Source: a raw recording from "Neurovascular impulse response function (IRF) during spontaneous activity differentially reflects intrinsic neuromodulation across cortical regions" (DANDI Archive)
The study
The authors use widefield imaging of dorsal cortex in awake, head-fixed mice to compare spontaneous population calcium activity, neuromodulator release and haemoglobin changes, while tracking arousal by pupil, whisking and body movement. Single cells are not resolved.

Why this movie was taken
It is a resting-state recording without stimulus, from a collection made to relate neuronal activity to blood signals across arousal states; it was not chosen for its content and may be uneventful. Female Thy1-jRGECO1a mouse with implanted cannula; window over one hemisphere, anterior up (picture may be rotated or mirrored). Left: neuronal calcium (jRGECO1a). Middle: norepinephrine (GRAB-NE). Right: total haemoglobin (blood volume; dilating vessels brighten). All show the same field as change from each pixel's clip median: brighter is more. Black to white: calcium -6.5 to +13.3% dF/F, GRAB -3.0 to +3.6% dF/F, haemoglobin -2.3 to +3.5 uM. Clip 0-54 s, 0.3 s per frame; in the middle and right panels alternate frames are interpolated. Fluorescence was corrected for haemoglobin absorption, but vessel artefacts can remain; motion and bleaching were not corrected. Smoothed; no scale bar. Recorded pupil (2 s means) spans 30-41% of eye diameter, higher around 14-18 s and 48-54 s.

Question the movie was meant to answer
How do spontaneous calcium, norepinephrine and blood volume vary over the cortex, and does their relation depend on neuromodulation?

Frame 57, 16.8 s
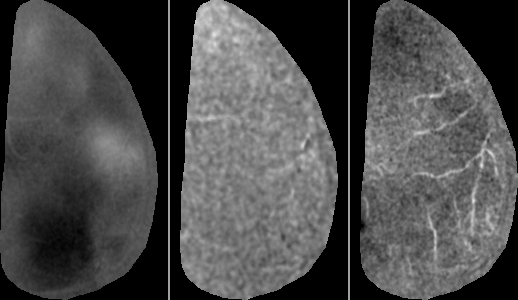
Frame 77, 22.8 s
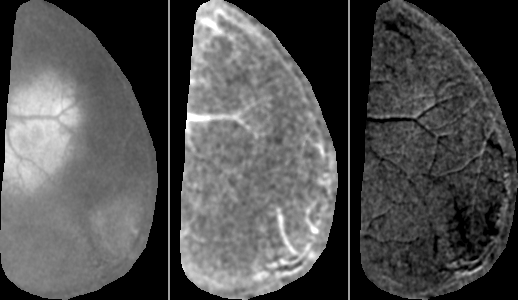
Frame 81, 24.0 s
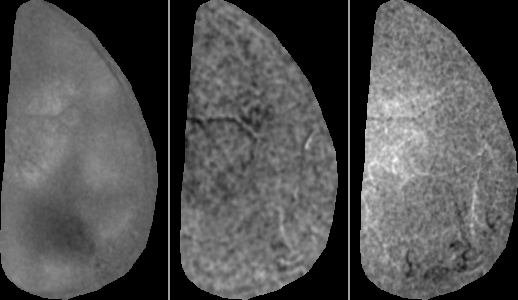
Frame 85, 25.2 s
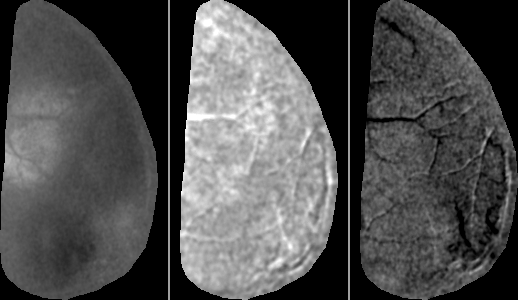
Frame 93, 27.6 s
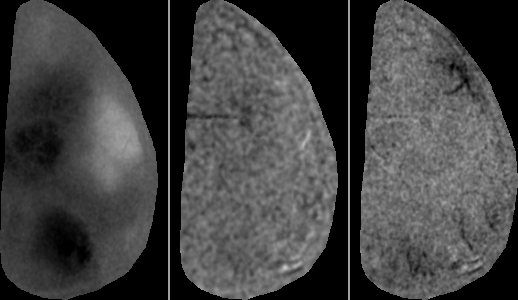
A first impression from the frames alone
Visual cortex falls into a deep trough as medial bursts end. After most medial bursts, calcium in a bordered posterior patch falls well below median within about 1-1.5 s of burst collapse: 16.8, 24.0, 26.1 (after the weak 25.2 s burst), 39.9, 44.7 and 53.1 s. The patch often rises late in the burst first (23.1, 36.9 and 47.7 s). The exception is the 36.3 s burst, where posterior calcium only returns to near median before the network re-ignites. In other work, movement raises gain in mouse visual cortex; a repeated undershoot at movement end could reflect loss of that drive or rebound inhibition (inference). Similar troughs also occur without a burst (4.2, 10.8 s), so chance coincidence must be excluded.

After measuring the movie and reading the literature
Visual-area calcium dips after bursts, but also anytime quiet
In this resting mouse, calcium in a patch at the back of the cortex fell to a low within about 2 s of all five bursts near the midline, but similar lows fill about three quarters of quiet stretches as well, and whether burst endings make them any deeper is not settled.

First, what could not be settled: movement offsets are known only as 2 s means, image motion could not be measured in trough frames, and the clip holds five medial bursts. Loss of movement drive and rebound inhibition are untested.

The first reader saw a posterior patch, probably visual cortex, darken as medial bursts end. The pixels partly agree. After 5 of 5 bursts posterior calcium reaches -5.5 to -6.5% dF/F within 2.1 s (4 of 5 below -4% at the strictest threshold). Of the reader's six frames, four are deep, 39.9 s is moderate and 24.0 s is not a trough. Dips are bordered, and blood volume follows local calcium by about 0.6 s with r=0.60, which suggests neuronal activity. The norepinephrine signal is also lower at troughs (r=0.40), so a shared optical contribution is not excluded.

Are they tied to burst ends? The patch makes 18 such dips, five before any burst and none inside one, and 78% of quiet 2.1 s windows contain one. The absence inside bursts exceeds chance (p=0.017), and other movies lean the same way in 10 of 10 comparisons, 3 significant. So troughs belong to quiet periods and return when a burst stops; this is the favoured reading (about 65%).

Some measurements point to an extra effect. A new trough begins within 2.1 s from 58% of quiet frames but after 5 of 5 offsets. Mean posterior calcium 0.6-2.1 s after offset is -2.70% against -1.43% in quiet time: p=0.036 with random windows, 0.028-0.044 when starting level is matched, but 0.079 with autocorrelation kept. Of 12 posterior peaks outside bursts, 8 are followed by a dip below -4% and only 4 by one as deep as -5.4%. Against it, a neighbouring disc shows the same tendency, depth does not scale with bout length, and 0 of 4 other calcium movies show a significant extra dip, though their medial events are mostly weaker. I give this 28%.

Processing matters. The zero line is each pixel's clip median, and quiet time averages -1.24% in the patch, which creates part of the undershoot. The display floor clips the deepest frames. Calcium was excerpted at every third 10 Hz frame, so faster rhythms could alias (inference); the 54 s excerpt limits the count.

The source paper was not available; its record is silent. The nearest opened paper, PMC5883328, shows V1 depolarising then hyperpolarising with running. PMC8417369 states that locomotion or arousal removes quiet-state down states, and PMC5444901 records such transitions in awake mice. Only a possible extra posterior undershoot in this mouse would be new, and it is unproven.

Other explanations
(1) Extra undershoot locked to burst or movement end (lost drive, rebound inhibition, slow hyperpolarisation), about 28%. For: 5/5 offsets; start-matched p 0.015-0.044; medial, lateral and anterior discs do not show it. Against: p 0.08-0.09 with autocorrelation kept; 0 of 4 other movies; no bout-length scaling; no multiple-comparison correction. It is not confined to the posterior disc: a disc anterior to it (pmcent) passes the stricter null for the mean (p=0.016; minimum p=0.157). Movement-offset 2 s bins (4): minimum -5.39 against -5.14, mean -2.43 against -1.51, not tested.
(2) Artefact alone, about 7%. The zero is a clip median, and quiet frames >3 s after bursts average -1.24%, which makes part of any undershoot. GRAB is also lower at troughs (-0.31 against +0.08; r=0.40 with calcium), which leaves shared optical or correction effects possible. Motion could not be measured in troughs: the vessel template was usable in 48 frames, none a trough. Haemoglobin lagging calcium argues against absorption as sole cause.
(3) Pure chance alignment of quiet troughs is the null of the main reading: 0.78^5 = 0.30 for rate alone, less probable when onset is required (0.07).

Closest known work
Nearest opened, PMC5883328: widefield voltage imaging in running mice; V1 depolarises then hyperpolarises, depending on bout duration. Same: area-specific two-phase activity with movement, including V1. Differs: voltage, treadmill, aligned to running onset; passages read do not describe a calcium trough at bout end.
PMC8417369 (opened): states that local up/down oscillations occur in quiet wakefulness and that arousal or locomotion eliminates the down state. Same: matches the main reading. Differs: a background statement in an amphetamine study, no burst-offset measurement.
PMC5444901 (opened): frequent up/down transitions in awake quiet mice, controlled by PV and SST cells. Same: quiet silent phases. Differs: patch clamp and optogenetics, no movement offset.
PMC10089924 (opened): visual cortex LFP at movement offset, resynchronisation through astrocyte norepinephrine signalling. Same: return to synchrony after movement. Differs: LFP and astrocytes, no regional calcium undershoot in passages read.
Left as new: only a possible extra posterior calcium undershoot at burst end, unproven.

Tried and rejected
Burst thresholds 1.5-4%: 5/5, or 4/5 at 4%. Shuffle over all times rejected as main null, since bursts hold no troughs. Posterior residual after regression on medial, lateral and anterior: -0.88 at offsets, p=0.06. Frame duplication: none (minimum difference 5.61 grey levels). Motion by vessel template: failed in troughs (0 usable of the trough frames), and template visibility follows posterior brightness (r=0.74), so it is no motion measure there; a known 1 px shift was recovered. Earlier statement that non-burst posterior peaks are followed by equally deep dips was too strong and is now counted (8 and 4 of 12).

